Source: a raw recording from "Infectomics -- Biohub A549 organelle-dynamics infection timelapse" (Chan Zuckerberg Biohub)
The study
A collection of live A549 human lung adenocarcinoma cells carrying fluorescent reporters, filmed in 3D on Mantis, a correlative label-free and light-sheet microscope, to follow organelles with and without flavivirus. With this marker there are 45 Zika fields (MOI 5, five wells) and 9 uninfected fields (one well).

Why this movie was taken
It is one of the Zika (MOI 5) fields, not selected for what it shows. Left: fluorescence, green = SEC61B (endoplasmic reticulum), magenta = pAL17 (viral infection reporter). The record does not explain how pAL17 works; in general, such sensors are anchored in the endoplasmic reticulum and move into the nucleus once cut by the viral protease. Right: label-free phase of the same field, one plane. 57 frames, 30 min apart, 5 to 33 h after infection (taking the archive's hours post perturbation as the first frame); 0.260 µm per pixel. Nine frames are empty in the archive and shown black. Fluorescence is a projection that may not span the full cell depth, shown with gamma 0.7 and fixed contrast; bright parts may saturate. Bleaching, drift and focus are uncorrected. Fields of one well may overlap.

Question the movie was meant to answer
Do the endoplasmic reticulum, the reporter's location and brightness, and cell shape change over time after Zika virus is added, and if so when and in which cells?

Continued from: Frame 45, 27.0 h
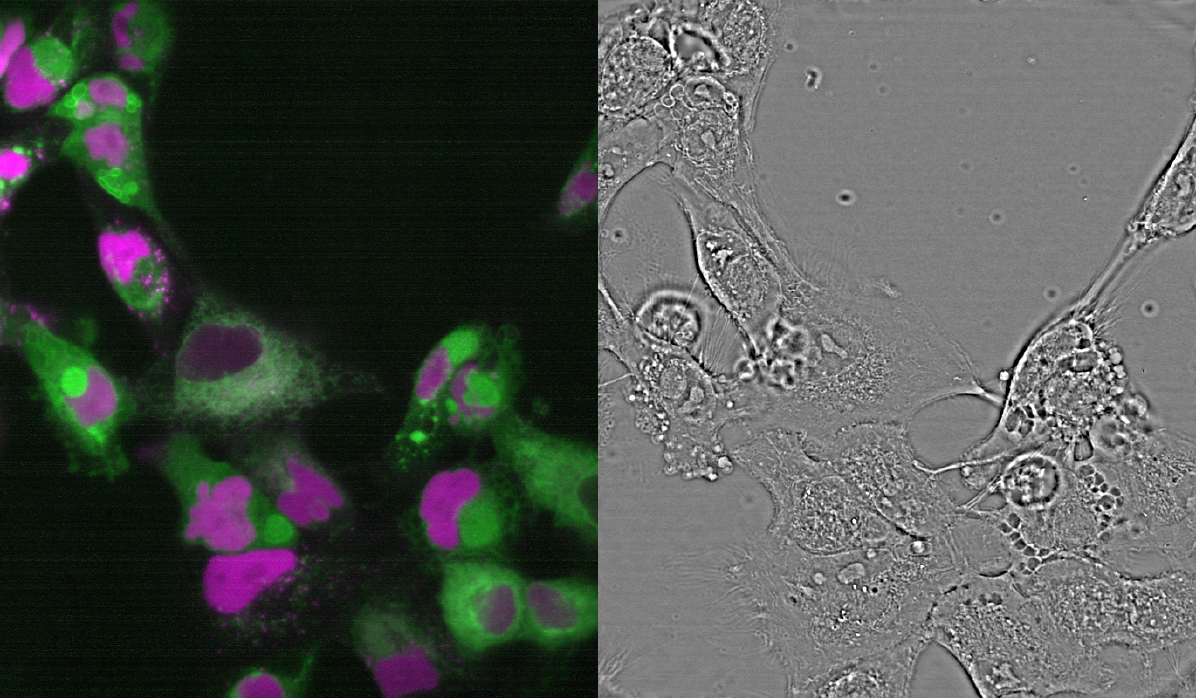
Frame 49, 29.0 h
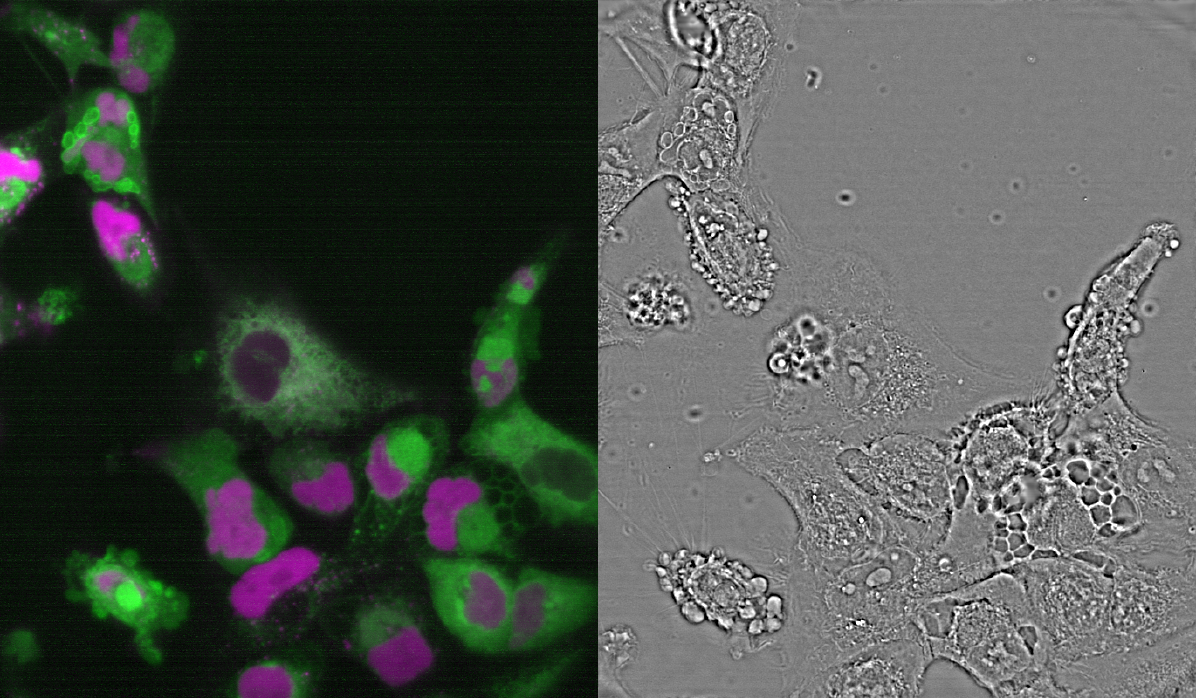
Vacuolation is now the clearest change in the reticulum. The honeycomb beside the pAL17-rich nucleus enlarges from 27.5 to 29 h, its dark holes still outlined by thin SEC61B strands and matching the phase compartments. The escaped cell, once the lower central switcher, follows: having settled beside it, it is fringed by clear compartments by 28 h, around its dense SEC61B mass and pAL17-rich nucleus. In the uppermost cell, SEC61B-rimmed compartments multiply into a chain around the nuclear lobes and match clear vesicles in phase. Swollen reticulum fits this last case best; in the others, reticulum may only surround other vacuoles. Zika is plausible in all three, but marker overexpression could contribute.

The migrating cell with the round SEC61B mass elongates by 28 h, then collapses onto retraction fibres and ends as a blebbed body with a shrunken nucleus. Death is possible, but earlier blebbed cells recovered. The corpse stays behind, ruling out completed engulfment. The puncta-rich cell above also contracts and blebs, retaining nuclear pAL17. The lobed-nucleus cell leaves the group beside its new partner.

The free-edge cell's nucleus folds into two lobes by 28.5 h yet stays pAL17-low.

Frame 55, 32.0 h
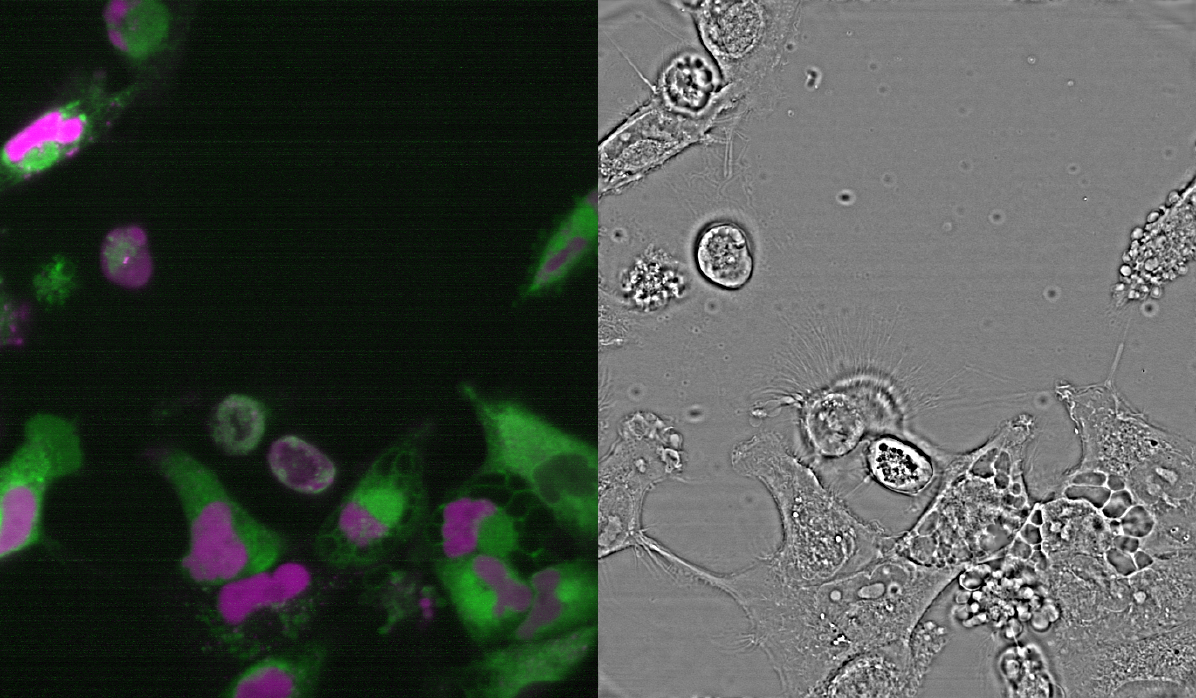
Death now accelerates while division apparently continues. The vacuolated uppermost cell, like its sister at 24 h, dies: it blebs by 30 h, scattering its SEC61B-rimmed compartments, and shrinks to a dim refractile sphere. The blebbed puncta-rich cell below it fragments by 30.5 h, as does the flower-lobed cell beneath the free-edge cell; both later become smooth spheres, suggesting secondary swelling. The latter's sister near the lower edge fragments by 32 h, so both daughters of the 14.5 h division die 8 to 10 h after their nuclei became pAL17-rich. Apoptosis fits all four, and viral damage is plausible, but still stronger pAL17 nuclei survive. The migrating cell with the round SEC61B mass instead respreads by 30.5 h and crawls away, removing the 29 h suspicion of death. The lobed-nucleus cell, pulled out with its partner, stays contracted and blebbed.

The pAL17-low free-edge cell probably enters mitosis. At 31.5 h SEC61B-lined folds cross its nucleus; by 32 h it is a sphere on radial retraction fibres, with reticulum around an irregular dark zone. Without daughters, early death remains possible.

Vacuolation becomes extensive in the escaped cell, the former lower central switcher: large clear compartments separated by SEC61B-containing strands fill its cytoplasm around the dense SEC61B mass, while its nucleus still holds pAL17.

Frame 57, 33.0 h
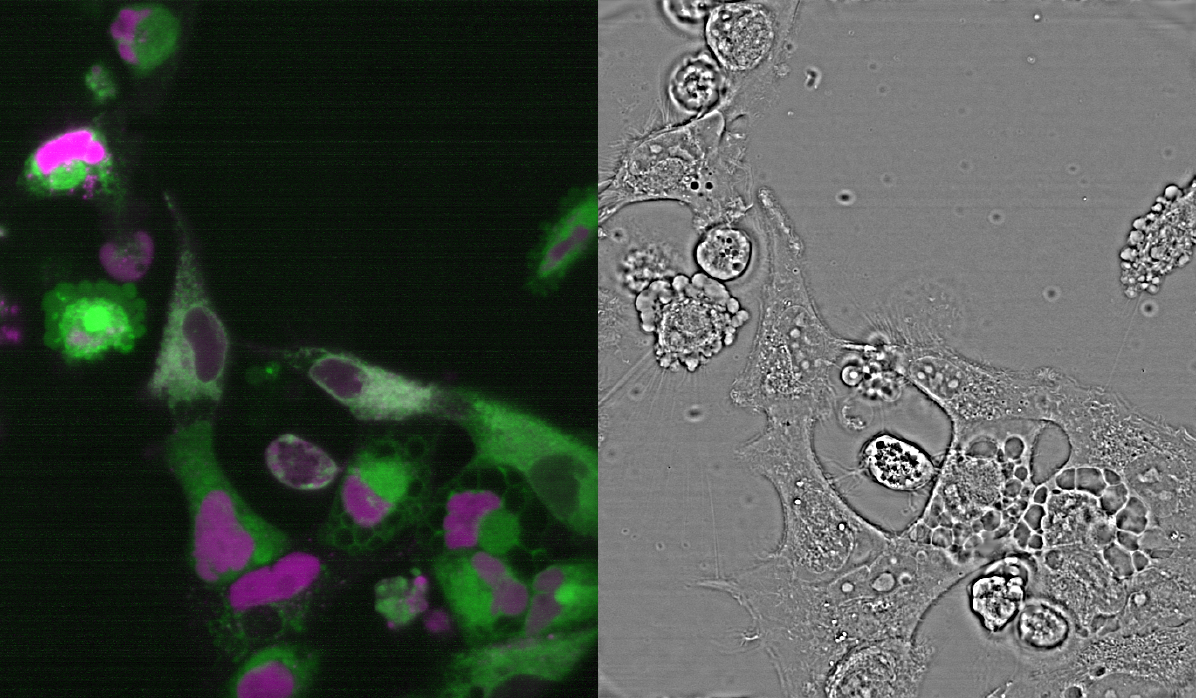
The pAL17-low free-edge cell completes division, settling the 32 h doubt. By 32.5 h two daughters have already flattened, and by 33 h each stretches along the margin, one toward the upper cells and the other toward the SEC61B-rich neighbour. SEC61B rims their nuclei, whose folds smooth into ovals. pAL17 still overlaps the reticulum and remains modest in both nuclei, so this lineage shows no clear cleavage even at 33 h; it may be uninfected or poorly infected.

The migrating cell with the round SEC61B mass crawls back from the left margin, then contracts into a ring of blebs by 33 h as its nucleus becomes indistinct. Early death is possible, but it recovered from the same state after 29 h.

In the vacuolated escaped cell, compartments grow rounder and crowd the nucleus, which keeps its pAL17. The nearby corpse condenses into smoother spheres. Vacuolation and death thus arise mainly in cells with nuclear pAL17, as Zika would predict. Uninfected cells of the same experiment keep pAL17 over their reticulum and show no comparable honeycomb at this time, which supports the link, though no single death here is proved to be viral.

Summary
Zika makes its proteins on the endoplasmic reticulum, where its protease can cut pAL17 and probably frees a fragment to enter the nucleus. At 5 h the A549 cells had a largely ordinary SEC61B mesh, and several nuclei already held some pAL17, as in uninfected cells. From about 7.5 to 14 h, individual cells confined pAL17 to the nucleus: first the SEC61B-poor cell, then the second-from-top free-edge cell and the lower central cell. The SEC61B-bright cell's daughters gained it more weakly by 14 to 16 h, and the two daughters of the 14.5 h division by 21.5 to 22 h. By 19 h many such cells had compact SEC61B masses indenting their nuclei. Divisions continued near 10, 13.5, 14.5, 26.5 and 32.5 h. Deaths came at 11.5, 18.5, 19.5 and 24 h and clustered after 29 h, when clear vacuoles filled some cells. The first free-edge switcher died at 19.5 h, and both daughters of the 14.5 h division at 30.5 and 32 h, but the SEC61B-poor cell survived. The meshlike upper central cell stayed pAL17-low and divided, so neighbours differed sharply, perhaps through unequal infection.

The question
Yes, cell by cell. Reporter location changes most clearly: the correlation between pAL17 and SEC61B holds near 0.6 to 9.5 h, falls to 0.46 at 12 h and 0.19 at 14.5 h, and is about zero from 19.5 h. Two other infected wells follow the same course, whereas three uninfected fields (one well, two of them overlapping) stay at about 0.5 to 0.65 to 33 h. A dengue reporter of the kind described began translocating at about 8 h and reached half-maximum at about 14 h (PMC9640912). Overall pAL17 brightness falls with and without virus, so brightness alone is not informative. Reticulum changes follow: globules and compact masses by 19 h, SEC61B-rimmed compartments by 24 h, honeycomb vacuoles from 27 h. Area occupied by cells falls from 0.44 of the field at 16 h to 0.29, and falls in both other infected wells, but roughly doubles in uninfected fields. Attribution to Zika is therefore well supported for the field, though not for each cell or death. Lobed nuclei, puncta and blebbing also occur uninfected.

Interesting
Compact SEC61B masses sit in nuclear indentations in many pAL17-rich cells, in this and two other infected wells, but not in the pAL17-low lineage or in sampled uninfected frames. Zika is known to gather reticulum clusters that grow, merge and converge beside the nucleus as main replication compartments (PMC10754076), now the likeliest reading; this argues against marker overexpression alone. Double-stranded RNA, NS3 and pericentrin staining would test it.

Late vacuoles crowd nuclei while the cells stay attached and their nuclei retain pAL17; one such cell is the former lower central switcher. This could be paraptosis-like swelling, reported for Zika in muscle cells (PMC7508361), but the vacuoles could instead be endosomal. I am fairly sure they are intracellular. Lumenal reticulum and LAMP1 markers, and a protease or polymerase inhibitor, would test this.

Blebbing is often reversible: the isolated cell recovered at 18.5 h, the detached pair at 25 h and the round-mass cell at 30.5 h. Uninfected cells bleb too, so contractility after lost adhesion is a moderate-confidence explanation. ROCK inhibition with a live caspase reporter would distinguish it from aborted apoptosis.

